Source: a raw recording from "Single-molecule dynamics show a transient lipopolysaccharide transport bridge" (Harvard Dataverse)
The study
The authors label one subunit of the LPS transport machine (LptA, B, C, D or E) in bacteria, inferred to be live Escherichia coli, and film single molecules by TIRF, which lights only the cell side next to the coverslip. Fast recordings (0.1 s per frame) are for tracking; slower ones are for spot lifetimes.

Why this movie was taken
It is one of several tracking recordings of labelled LptC, the inner-membrane-anchored subunit, in cells carrying arabinose-inducible LptC(G153R), a mutant with disrupted binding to LptA. Here it is induced (arabinose concentration unknown); uninduced recordings are the control. Whether the induced copy is itself labelled is not stated. Yellow to white: LptC (tag and dye unknown). Blue: cell bodies from one inverted phase-contrast still taken about 19 s earlier, repeated in every frame, possibly offset. 150 frames, 0.10 s apart, 0 to 15.2 s, the start of a 41 s recording; no stimulus during it. Crop 30.7 µm wide, 0.080 µm per pixel, smoothed, static background subtracted, fixed contrast that saturates the brightest objects, no bleach or drift correction. Spots may bleach, blink or leave the lit zone; some may be dye on the glass.

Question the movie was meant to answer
How do individual LptC spots move and persist when LptC(G153R) is induced, compared with uninduced cells?

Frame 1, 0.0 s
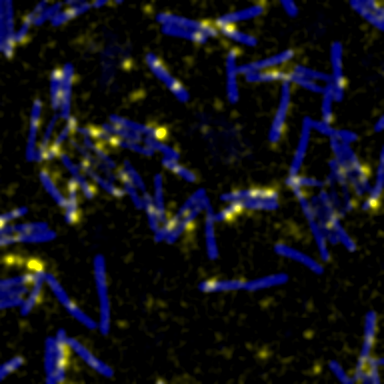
The cells here are probably live *E. coli*, whose outer membrane needs a constant supply of LPS. From other work, the ABC transporter LptB2FG uses ATP to extract LPS from the inner membrane and passes it to LptC, which is held there by a single transmembrane helix. LptC's periplasmic domain hands LPS to LptA, which bridges the periplasm to LptDE in the outer membrane. An LptC in a complete bridge is tethered to both membranes and should move little, whereas one without LptA should be freer to diffuse. The induced LptC(G153R) binds LptA poorly, so it may compete for transporters and leave them unbridged. The recording tests this through how LptC spots move and persist, although whether the mutant itself carries label is unknown.

At the start, many cells carry one to a few distinct LptC spots along their length or near their ends, while others show almost none. This fits sparse labelling, and LptC outside the thin lit zone is missed. The brightest patches probably contain several molecules or clumped dye. Spots well away from any cell are probably dye on glass, while those beside cells may reflect the earlier, possibly offset cell image. One frame cannot separate bridged from diffusing LptC.

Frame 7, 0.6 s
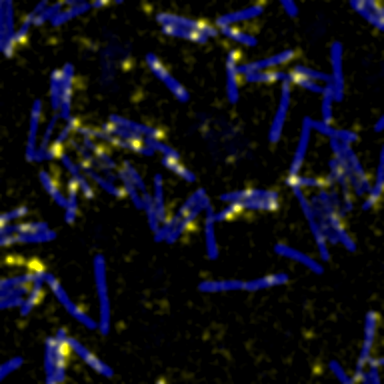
The cells show two kinds of LptC behaviour at once. In the crowded group of cells, one LptC spot holds its place through most of the interval, and another brightens at about 0.3-0.4 s and then stays put. Such LptC could be tethered in a bridge, held by some other contact, or stuck to the glass. Nearby spots smear along a cell, shift or vanish within one or two frames, as expected for LptC diffusing in the inner membrane, though bleaching, blinking or leaving the lit zone would also remove them.

In the isolated pair of end-to-end cells, a spot near one end fades as another appears near the far end. They overlap at 0.4 s, several micrometres apart, so these are probably different molecules rather than one travelling. A saturated spot in the crowded group dims abruptly by 0.2 s, consistent with a patch of several labels losing some. Spots away from cells mostly stay put, supporting dye on glass for those. This mix alone cannot be credited to LptC(G153R) without the uninduced control.

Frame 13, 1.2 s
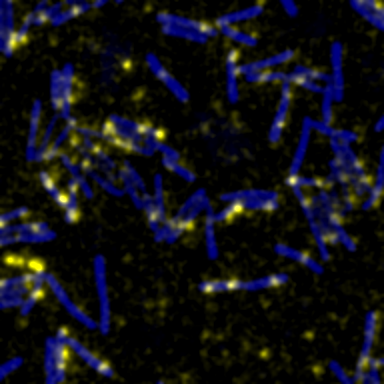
Individual LptC molecules seem to switch between roaming and holding still within a fraction of a second, so the mobile and still classes may not be fixed. In the cell trailing from the crowded group, two spots at 0.6-0.7 s blur along the axis at 0.8 s, condense into one bright spot for 0.9-1.0 s, then dim almost to nothing by 1.2 s. A diffusing LptC may have paused there, or two crossed; a hold this brief is weak evidence for a bridge.

At one cell end in that group, LptC stays put throughout. Another holds until 0.8 s and is gone at 0.9 s, as expected if a single label bleached or left the lit zone. In a different cell LptC appears at 0.9 s and stays. The nearly empty half of the isolated pair gains two spots by 1.1-1.2 s, probably LptC diffusing into the lit zone or labels recovering from blinking, since new synthesis would be too slow.

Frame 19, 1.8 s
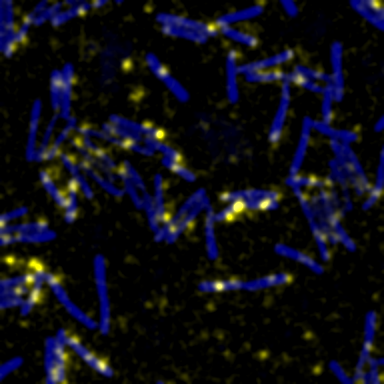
The LptC population still mixes held and roaming molecules, and two new holds last longer than the brief pause noted before. In the crowded group, a smeared LptC signal gathers into one bright spot by 1.4 s, stays within about a spot's width through 1.6 s, then dims at 1.7 s. In a nearby cell, another LptC spot keeps its place from 1.2 to 1.6 s before fading. Binding to a partner could hold them, but their loss could be release, bleaching or leaving the lit zone, so these are not bridge lifetimes. LptC at the persistent cell end dims at 1.5-1.6 s and recovers in place, so dimming alone need not mean departure.

In the isolated single cell, a faint LptC signal stays near mid-cell through the whole interval and brightens by 1.7-1.8 s. A separate spot is visible at the lower pole, roughly 2.5 µm away, only from 1.3 to 1.6 s. The two are present together, so they are different molecules and nothing has travelled between them.

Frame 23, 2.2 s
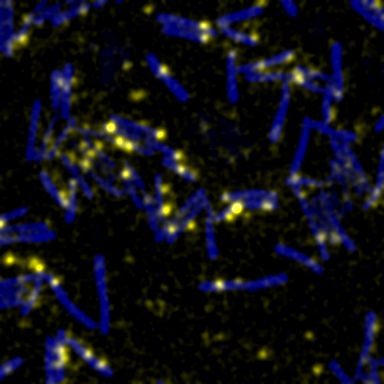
LptC remains a mix of restrained and mobile molecules, and some of the held ones now outlast the brief pauses. In the isolated single cell, the faint mid-cell LptC has brightened and keeps its place from 1.8 to 2.2 s. A freely diffusing inner-membrane protein would probably drift about half a micrometre in that time, taking the 0.13 µm²/s measured for TatA in *E. coli* (PMC4276291), so this LptC looks restrained. A bridge could do that, but so could LptB2FG alone: LptC's LptA-binding C-terminal region can be deleted without losing its binding to the inner-membrane complex (PMC4986956), so losing LptA need not free LptC from its transporter.

In the crowded group, one LptC spot broadens and resolves by 2.0 s into two, less than a micrometre apart, which then stay put. These are probably two molecules that overlapped before. LptC also brightens at a nearby cell end by 2.1-2.2 s. In the isolated pair, LptC at the far end is lost after 2.0 s, while its partner's spot dims at 2.1 s and recovers in place, again consistent with blinking or brief motion out of focus.

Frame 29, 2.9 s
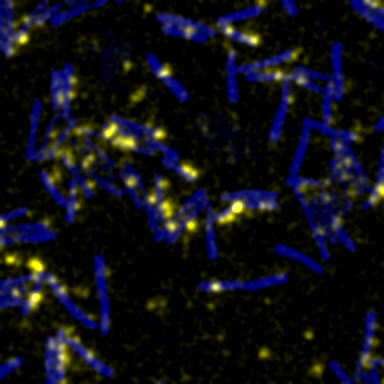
LptC shows an intermediate behaviour here, between held and freely roaming. In the middle of the crowded group, one LptC spot creeps roughly 0.7 µm along its cell between 2.2 and 2.9 s in mostly small steps. LptC still bound to the bulky LptB2FG would probably diffuse slowly like this, though tracking is needed to separate that from ordinary diffusion. In the adjoining cell, LptC brightens by 2.3-2.4 s and then barely moves through 2.9 s, so the creep is not drift of the whole field. A bridge or another fixed contact could hold it.

Elsewhere in the group, two LptC spots fade or blur, and signal gathers near that cell's end by 2.8-2.9 s, as expected if mobile LptC moves along the membrane.

In the isolated single cell, LptC dims near 2.6 s but is back in place by 2.7 s. This probably extends its earlier hold past a second, although replacement by another molecule is possible.

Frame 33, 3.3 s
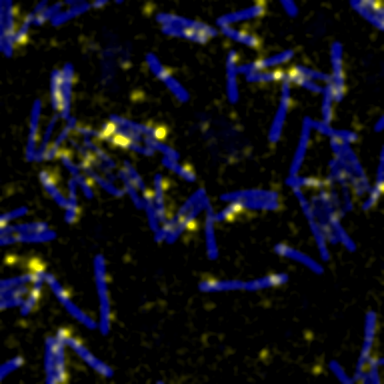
LptC keeps brightening and dimming, while a few molecules hold position. In the isolated single cell, the held LptC stays put and bright through 3.2 s, then dims in place at 3.3 s without being lost. If it is the same molecule, it has been held for about 1.5 s. It dimmed and recovered in the same place at 2.3-2.7 s, so this dimming is no sign of release either and fits blinking or a slight move out of the lit zone.

In the crowded group, a bright chain of LptC spots along one cell thins between 3.1 and 3.3 s, while a spot under 2 µm away stays bright, so this is not a field-wide loss of focus. At another cell end, LptC blurs at 3.0 s, then gathers into a saturated spot by 3.2 s, probably several molecules converging or labels recovering.

In the isolated pair, LptC creeps roughly 0.4 µm toward the near end as it dims, consistent with slow membrane diffusion. Another appears near the far end at 3.1 s and stays; because both coexist, they are separate molecules.

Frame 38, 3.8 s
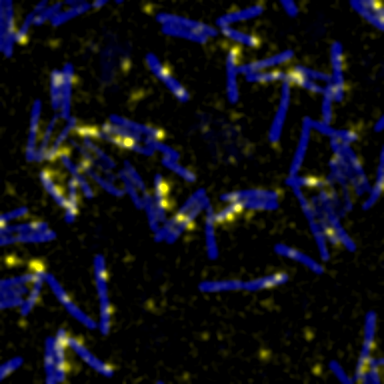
LptC in one of the brightest patches disperses, so that patch was probably several mobile molecules rather than a fixed clump of dye. In the crowded group, its signal first stretches along the neighbouring cell (3.4-3.5 s), becomes a string of spots by 3.6 s, and by 3.8 s lies about 1.7 µm away, with little left at the start. Diffusion of unbridged LptC in the inner membrane could do this, though bleaching and newly visible molecules may exaggerate the shift. The adjacent patch resolves into two unequal spots, the brighter one only about half a micrometre from the original centre.

In the isolated single cell, the held LptC is bright again by 3.4 s and keeps its place through 3.8 s, extending its hold to about 2 s. In the lone cell beside the group, LptC brightens in the upper half at 3.6 s and holds, while a second spot in the lower half starts to creep along the cell. In the end-to-end pair, the near-end LptC is lost by 3.4 s. The far-end signal stretches because a second spot lies beside it, about 0.8 µm closer to mid-cell; the outer one keeps its place.

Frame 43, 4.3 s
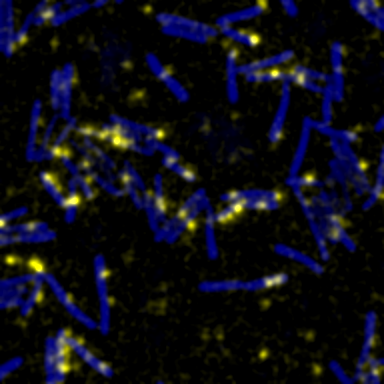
LptC in one crowded-group cell spreads quickly along the membrane while LptC close by stays fixed, so mobile and restrained molecules still coexist. Two bright spots about 1.2 µm apart at 3.8 s become one elongated patch by 3.9 s. The signal then breaks up along the cell axis, and by 4.3 s only a dim remnant is left, about 1 µm from the brighter starting spot. Several membrane-diffusing LptC molecules could do this, though bleaching probably contributes to the dimming. In the right arm of the V-shaped cells, a single LptC spot that had stayed still begins to creep away from the base after 3.9 s.

At a junction of two cells in the group, diffuse LptC signal condenses into a compact spot by 4.1 s and is brightest at 4.3 s. Convergence or recovery from blinking could explain that; it need not mean binding.

The lone cell beside the group shows both behaviours in one membrane. Its upper LptC dims at 4.0 s and recovers in place, extending its hold to about 0.7 s, while its lower LptC creeps nearly 1 µm toward mid-cell between 3.6 and 4.2 s. A bridge, LptB2FG or another contact could restrain the first.

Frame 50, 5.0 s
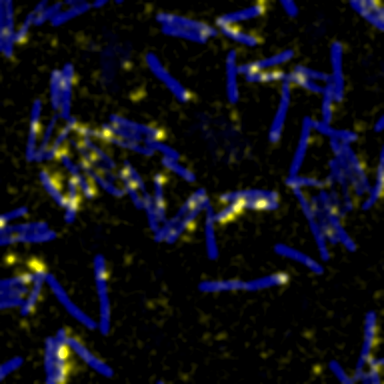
A single LptC molecule probably makes a clear slow run here. In the right arm of the V-shaped cells, one spot that began to creep in the last interval moves a further 1 µm away from the base between 4.3 and 5.0 s, in mostly small steps. Steady, gradual movement fits membrane diffusion slowed by a bulky partner such as LptB2FG, although ordinary diffusion can also drift one way for this long. In the bundle at the top of the group, LptC in the saturated patch instead thins out. Two lobes dominate at 4.4-4.5 s; one then fades or disperses, while the other dims but keeps its place through 5.0 s, as expected for several labels at one site leaving or bleaching in turn.

In the trailing cell, two LptC spots fade in place from 4.7 to 5.0 s, so their loss says little about unbinding.

In the end-to-end pair, the inner of two neighbouring far-end spots is lost after 4.5 s, and the outer one drifts only about 0.3 µm toward the pole by 5.0 s.

In the isolated single cell, mid-cell LptC fades in place after 4.2 s and is gone by 4.6 s, ending a stay of about 2.7 s. A spot then appears roughly 2.5 µm away at the pole at 4.8 s, probably another molecule.

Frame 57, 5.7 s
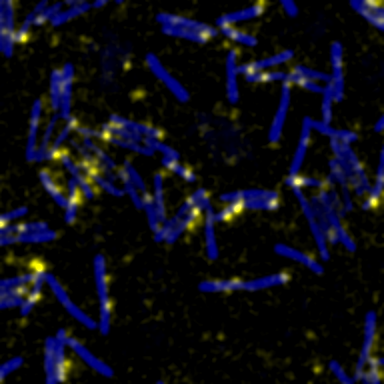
LptC at one pole in the crowded group probably loses some of its labels rather than being released: its spot holds from 5.0 to 5.3 s, drops sharply by 5.5 s, and a dimmer remainder stays in place. Since the start this spot has strayed by less than 0.2 µm, and its position jitters no more than that of spots on bare glass, so it may be a fixed clump of label rather than bridged LptC. A saturated spot beside other cells, possibly dye on glass, also loses at least half its brightness between 5.3 and 5.5 s without moving. Abrupt loss in place therefore cannot be counted as unbinding.

At the group's edge, LptC becomes visible in two almost empty cells by 5.3-5.5 s, as two spots about 1.5 µm apart that stay through 5.7 s. Molecules probably diffused into the lit zone or recovered from blinking, and both now look briefly restrained.

In the end-to-end pair, far-end LptC stays visible but wanders by up to about 0.6 µm near the pole, which fits polar confinement better than a tight tether. In the lone cell beside the group, the upper LptC held since 3.6 s fades after 5.4 s, a stay of about 2 s. A lower spot appears about 2.4 µm away at 5.5 s while the upper is still faintly there, so it is a different molecule.

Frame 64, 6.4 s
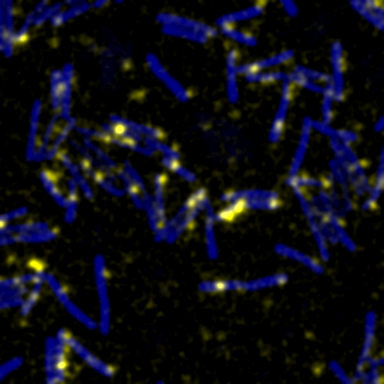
LptC spreads from one site while another gathers close by, so neighbouring sites differ in how mobile their LptC is. In the crowded group, a bright spot at the end of the cell bundle stretches at 5.9 s, breaks into lobes and is mostly dispersed by 6.3 s. About 1 µm away, a dim patch brightens to saturation by 6.2 s and then stays within roughly 0.2 µm. LptC may have diffused from the first site to the second, but these crowded cells cannot be traced as one membrane.

The two newly visible LptC spots at the group's edge part ways: one is lost by 5.8 s. The other keeps its place to 5.9 s, blurs at 6.0 s and is then seen about 0.4 µm farther along through 6.4 s. It is slow rather than fixed, and a second molecule could have taken over during the blur.

Near the base of the V-shaped cells, a new LptC spot appears at 5.8 s and creeps up from the base. In the end-to-end pair, far-end LptC remains visible but drifts about 0.7 µm back from the pole. That argues against a tight tether and for slow or confined diffusion, though replacement remains possible.

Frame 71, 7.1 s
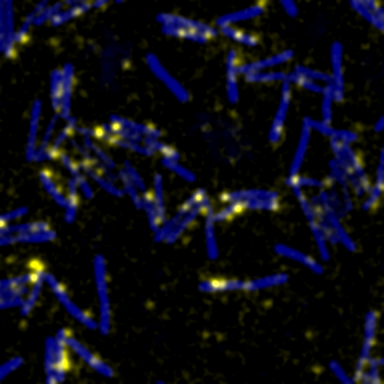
LptC leaves the saturated site that formed in the last interval, so that gathering was temporary and probably held several mobile molecules rather than fixed dye. In the crowded group, its signal holds until 6.6 s, spreads into a patch by 6.7 s, dims, and by 7.1 s resolves into two spots about 1.4 µm apart. At the other end of the cell bundle, the brighter lobe of LptC fades mostly in place after 6.7 s while its partner persists. Bleaching could explain that loss without release.

Mid-group, one LptC creeps about 0.4 µm by 6.7 s and is lost by 7.0 s. A neighbour about 0.8-1 µm away is visible beside it from 6.6 s and outlasts it, so these are two molecules and not one that jumped.

In the end-to-end pair, far-end LptC disappears after 6.5 s, by release, bleaching or departure, having wandered near that pole since 4.8 s or earlier. In the near half, LptC alternates between one spot and two within about 1 µm, suggesting mobile molecules that cross. Near the base of the V-shaped cells, the spot that appeared at 5.8 s is still visible at 7.1 s, about 0.7 µm from where it began.

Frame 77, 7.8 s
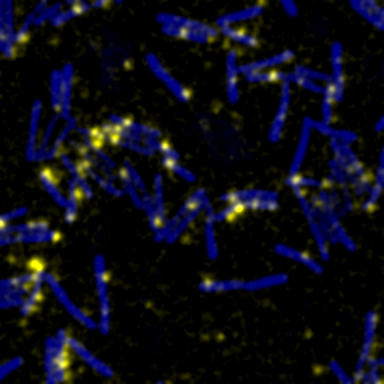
LptC splits into separate molecules at one site while staying restrained at others. Beside the short cell trailing from the crowded group, its signal swells into a curved patch by 7.3-7.4 s, then resolves by 7.7 s into two spots about 1.4 µm apart. These are probably several mobile LptC that briefly came close, though that patch may span more than one cell. At the nearby bundle end, two bright LptC spots become a shifting chain by 7.5 s, which also fits several mobile molecules.

LptC near the base of the adjoining V-shaped cells barely moves, dimming at 7.7 s and recovering in place, while a spot 2 µm away is lost after 7.2 s. A bridge, LptB2FG alone or another contact could hold it.

In the end-to-end pair, saturated LptC drops abruptly between 7.2 and 7.3 s, leaving weaker signals; by 7.8 s one lies nearer the pole. Labels bleaching together or leaving the lit zone, or molecules separating, would explain that, so the drop is not evidence of unbinding.

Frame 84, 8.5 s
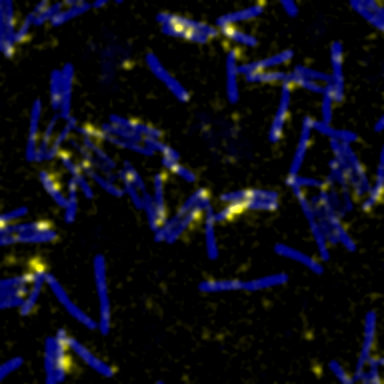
LptC disperses from crowded sites while some nearby molecules remain restrained. At the top of the crowded group, a saturated patch breaks into separate spots within 0.1 s. One bright spot dominates by 8.2 s, leaving a weaker elongated signal at 8.5 s, as expected for mobile LptC spreading, with bleaching probably adding to the loss. In the group's left-hand cell, LptC leaves the upper pole along the axis by 8.0 s, becomes diffuse, and regathers weakly about 1 µm away.

The two spots that separated beside the trailing cell keep their places until 8.0 s, then dim together by 8.2 s. Mid-group LptC fades at the same moment and returns by 8.4 s about 0.3 µm off, so a blink or replacement fits.

LptC at the base of the V-shaped cells persists. It can be followed as one spot since 5.8 s, about 2.7 s, over which it has wandered across nearly 0.9 µm of the cell; only since about 7 s has it kept within roughly 0.35 µm. That is slowed LptC rather than a fixed tether, and binding to LptB2FG alone would suffice. In the end-to-end pair, LptC near one pole fades, returns by 8.2 s and is lost again by 8.5 s.

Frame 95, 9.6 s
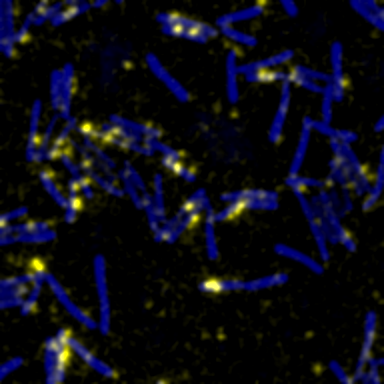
LptC gathers near one pole of the end-to-end pair, where membrane-anchored molecules can meet without a bridge. Its signal there is weak at 8.9-9.0 s, resolves into two close spots at 9.2 s and merges into a saturated patch by 9.6 s. At least two labels probably came together, or recovered from blinking.

In the V-shaped cells, LptC at the base stays until 8.7 s, fades, returns within about half a micrometre at 9.1-9.2 s and is lost again. Up to the first fade it was visible for about 3 s, part of that while wandering, so it was slow but not fixed; its return could be blinking or replacement. LptC in the right arm creeps roughly 0.8 µm away from the base by 9.6 s and meets a second spot higher in the arm. This is consistent with slow diffusion, perhaps while bound to LptB2FG.

At the upper left of the group, LptC stays within a few tenths of a micrometre while brightening to saturation by 9.2 s, then dimming. That place probably holds a changing number of active labels, so its persistence is not one molecule's lifetime.

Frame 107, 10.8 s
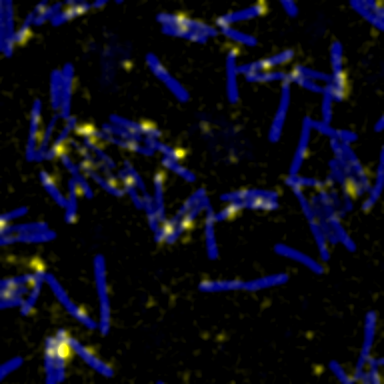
LptC leaves the polar gathering in the end-to-end pair, so that patch was probably several molecules sharing a confined membrane. The brightest signal lies about 0.6 µm from its earlier centre, toward mid-cell, at 9.8-10.0 s and dims by 10.2 s. LptC then brightens at the pole at 10.4-10.6 s and is almost gone by 10.8 s. Diffusion can explain the spread, with bleaching or blinking likely adding to the losses.

At the base of the V-shaped cells, LptC is bright at 9.8 s, nearly absent at 10.0-10.2 s, then returns and strengthens through 10.8 s. Repeated signal at one site could reflect blinking, but also repeated visits by mobile LptC, which weakens restraint as its explanation.

In the trailing cell, one LptC spot stays within about 0.4 µm from 10.0 to 10.8 s, so it looks more restrained. It saturates as its neighbour disappears, so the two may have converged. At the lower end of the bundle, LptC instead creeps about 0.7 µm before fading, consistent with slow diffusion.

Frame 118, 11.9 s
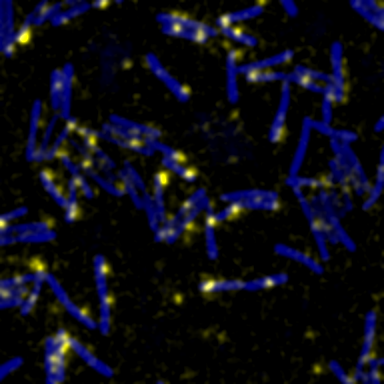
LptC at the base of the V-shaped cells looks restrained again. After its earlier gap it stays within about 0.3 µm from 10.8 to 11.7 s, and LptC in the right arm is similarly still. Both dim by 11.9 s, so bleaching, blinking or loss of a partner could end these holds.

In the bundle at the top of the crowded group, LptC instead keeps rearranging: two bright spots at 11.4-11.5 s are closer together by 11.7 s and mostly lost by 11.9 s, as expected for several mobile molecules.

In the trailing cell, LptC dims as a second spot appears nearly 2 µm away, near the cell's end, by 11.2 s; both then persist. Separation of converged molecules or a newly visible one would fit.

LptC appears at one pole of the isolated single cell by 11.0 s and stays about 0.9 s, through binding or polar confinement. In the end-to-end pair, polar LptC regathers from 11.5 s and saturates by 11.9 s, so that pole is repeatedly repopulated rather than permanently occupied.

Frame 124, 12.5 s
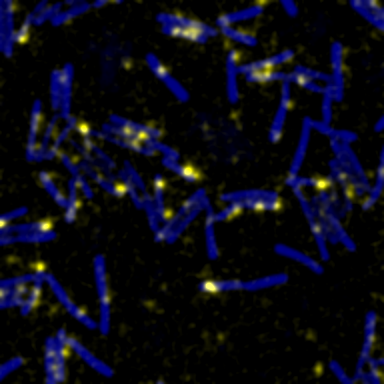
LptC at two cell ends disappears and regathers within half a second, so repeated signal at a pole need not be one tethered molecule. In the end-to-end pair, the polar signal falls sharply by 12.2 s, returns at 12.3 s and saturates by 12.5 s. At the trailing cell's end, LptC brightens into two touching lobes at 12.1 s, almost vanishes at 12.2 s, then rebuilds. Mobile LptC returning to a confined end would do this, as would labels blinking or leaving the lit zone.

One spot within the crowded group sets a standard for a truly fixed label. It has kept the same place and a steady brightness since 0.0 s, then drops to background at 12.0-12.1 s, as expected when a single dye bleaches. Its position jitters by only about 0.04 µm, like spots on bare glass, so it is probably stuck dye, though an immobile LptC cannot be excluded. Its 12 s of steady signal suggests that bleaching is slow compared with most LptC stays.

Mid-group, another LptC stays within about 0.2 µm throughout while its brightness varies, so it looks restrained.

In the isolated single cell, polar LptC is lost by 12.0 s. A spot 2.5 µm away, probably another molecule, then holds for 0.5 s.

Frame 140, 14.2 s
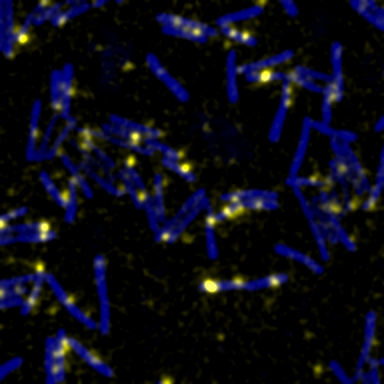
Several LptC signals now hold for about a second while LptC at one pole turns over, so long occupancy arises in different ways. Mid-group, the bright LptC spot seen since 12.0 s stays within about 0.3 µm to 13.7 s, some 1.7 s in all, then stretches by 13.9 s and is mostly lost by 14.2 s. Stretching before loss fits release into diffusion better than the in-place fading seen elsewhere, though a crossing molecule could mimic it. A spot that appears 1.7 µm away by 13.7 s coexists with it, so is not the same molecule.

At the base of the V-shaped cells, LptC strengthens by 12.9 s and stays within about 0.3 µm through 14.2 s. Restraint is plausible, but so is repeated occupancy of that site.

In the end-to-end pair, polar LptC vanishes by 13.0 s and is saturated again by 13.9 s. In the other half, empty at 12.5 s, LptC appears at 12.8-12.9 s and then persists through 14.2 s. Both ends are lit together at 12.9 s, about 5 µm apart, so this is not LptC crossing over. The polar loss is local, and fits mobile molecules or blinking.

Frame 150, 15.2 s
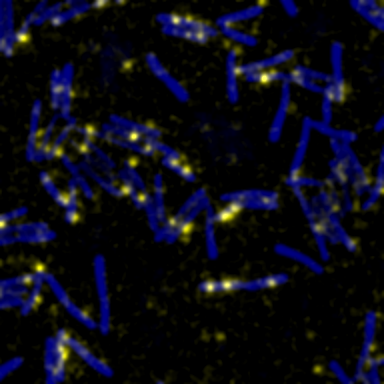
LptC leaves the base of the V-shaped cells after a long stay, which began by 12.9 s and so lasted nearly 2 s. Its signal shifts by up to about 0.4 µm at 14.3-14.5 s, is back by 14.7 s and dims by 14.9 s, so it was loosely held rather than fixed. Two spots then appear along the right arm, over 1 µm from the base, and only they remain at 15.2 s. A dim base spot coexists with both at 15.0 s, so one released molecule cannot explain the change; several LptC diffusing away, or new arrivals, could.

In the end-to-end pair, the saturated polar LptC weakens as a second spot forms about 1.1 µm away by 14.7 s. It could have left the polar patch, but LptC farther along the cell disappears just beforehand and may instead have moved poleward.

Mid-group, one LptC spot vanishes by 14.4 s and returns in place by 14.9 s, as expected for a blinking restrained molecule or reoccupation of the site.

Mobile and restrained LptC still coexist at the end; attributing that balance to LptC(G153R) requires comparison with uninduced cells.

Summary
LptC, anchored in the inner membrane, receives LPS from LptB2FG and passes it to LptA in the bridge to the outer membrane. From other work, bridged LptC should move little and unbridged LptC should diffuse. Here LptC does both throughout, often within one cell. Some spots hold for two to three seconds, dimming and recovering in place: one in the isolated single cell (1.8-4.5 s), one in the lone cell beside the group (3.6-5.6 s), one mid-group (12.0-13.7 s) and one at the base of the V-shaped cells (12.9-14.7 s). Others creep, most clearly 1.6 µm along the right arm of the V between 3.9 and 5.2 s, probably slow membrane diffusion. Crowded patches break up within tenths of a second (3.4-3.8 s, 6.6-7.1 s), so they probably contain several mobile molecules. At one pole of the end-to-end pair, LptC gathers by 9.6 s, is almost gone by 10.8 s, and later refills. LptC signal over the cells falls only about 15% in 15 s, and one fixed spot shines steadily for 12 s, so bleaching alone is unlikely to explain most sub-second losses; movement, leaving the lit zone or blinking are likelier. There is no clear shift from one behaviour to the other.

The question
Partly. With LptC(G153R) induced, LptC ranges from spots held within about 0.3-0.4 µm to spots that creep or disperse within a few frames. Clear holds last roughly 0.5-3 s. These are visibility times, not bridge lifetimes, because dimming, recovery and replacement are common. Held LptC still jitters by about 0.1-0.15 µm, against 0.04 µm for spots on bare glass, so it is restrained rather than immobile. It could be bridged, bound to LptB2FG alone or merely confined: TonB, another inner-membrane protein, stays within a radius of about 0.27 µm (PMC5147803). Simple linking of spots in three induced and two uninduced recordings gave overlapping values: mean squared displacement over 0.4 s was 0.08-0.10 µm² induced and 0.09-0.11 µm² uninduced, and one-second holds were about equally common. So no effect of the mutant shows at this level. Crowding, stuck label and the few recordings could hide one, and whether the mutant copy is labelled is unknown.

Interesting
1. One pole of the end-to-end pair repeatedly fills and empties (9.6, 10.8, 11.9, 13.0, 13.9 s). LptC may be captured there, or may merely be confined where the membrane ends. I am fairly sure of the recurrence, unsure of the cause. Tracking an unrelated inner-membrane protein with one transmembrane helix would test this.

2. LptC near the base of the V-shaped cells recurs (5.8-8.7, 10.4-12.3 and 12.9-15.0 s), though about 1 µm nearer the base in the later two spells. The base could be a lasting transport site visited by several molecules, or just a confined cell end. Confidence is low. Two-colour imaging with LptD, or a dye that blinks less, could separate these.

3. Some of the longest-lived spots within cells are as still as dye on bare glass: a pole spot in the crowded group (0-6.5 s) and a spot among its cells (0-12.0 s, lost in one step). They could be stuck label or LptC fixed to the cell wall or outer membrane. I am confident of their stillness, not their identity. Counted as bridges, they would inflate the immobile fraction; filming unlabelled-protein cells stained with the same dye would show how many are LptC.

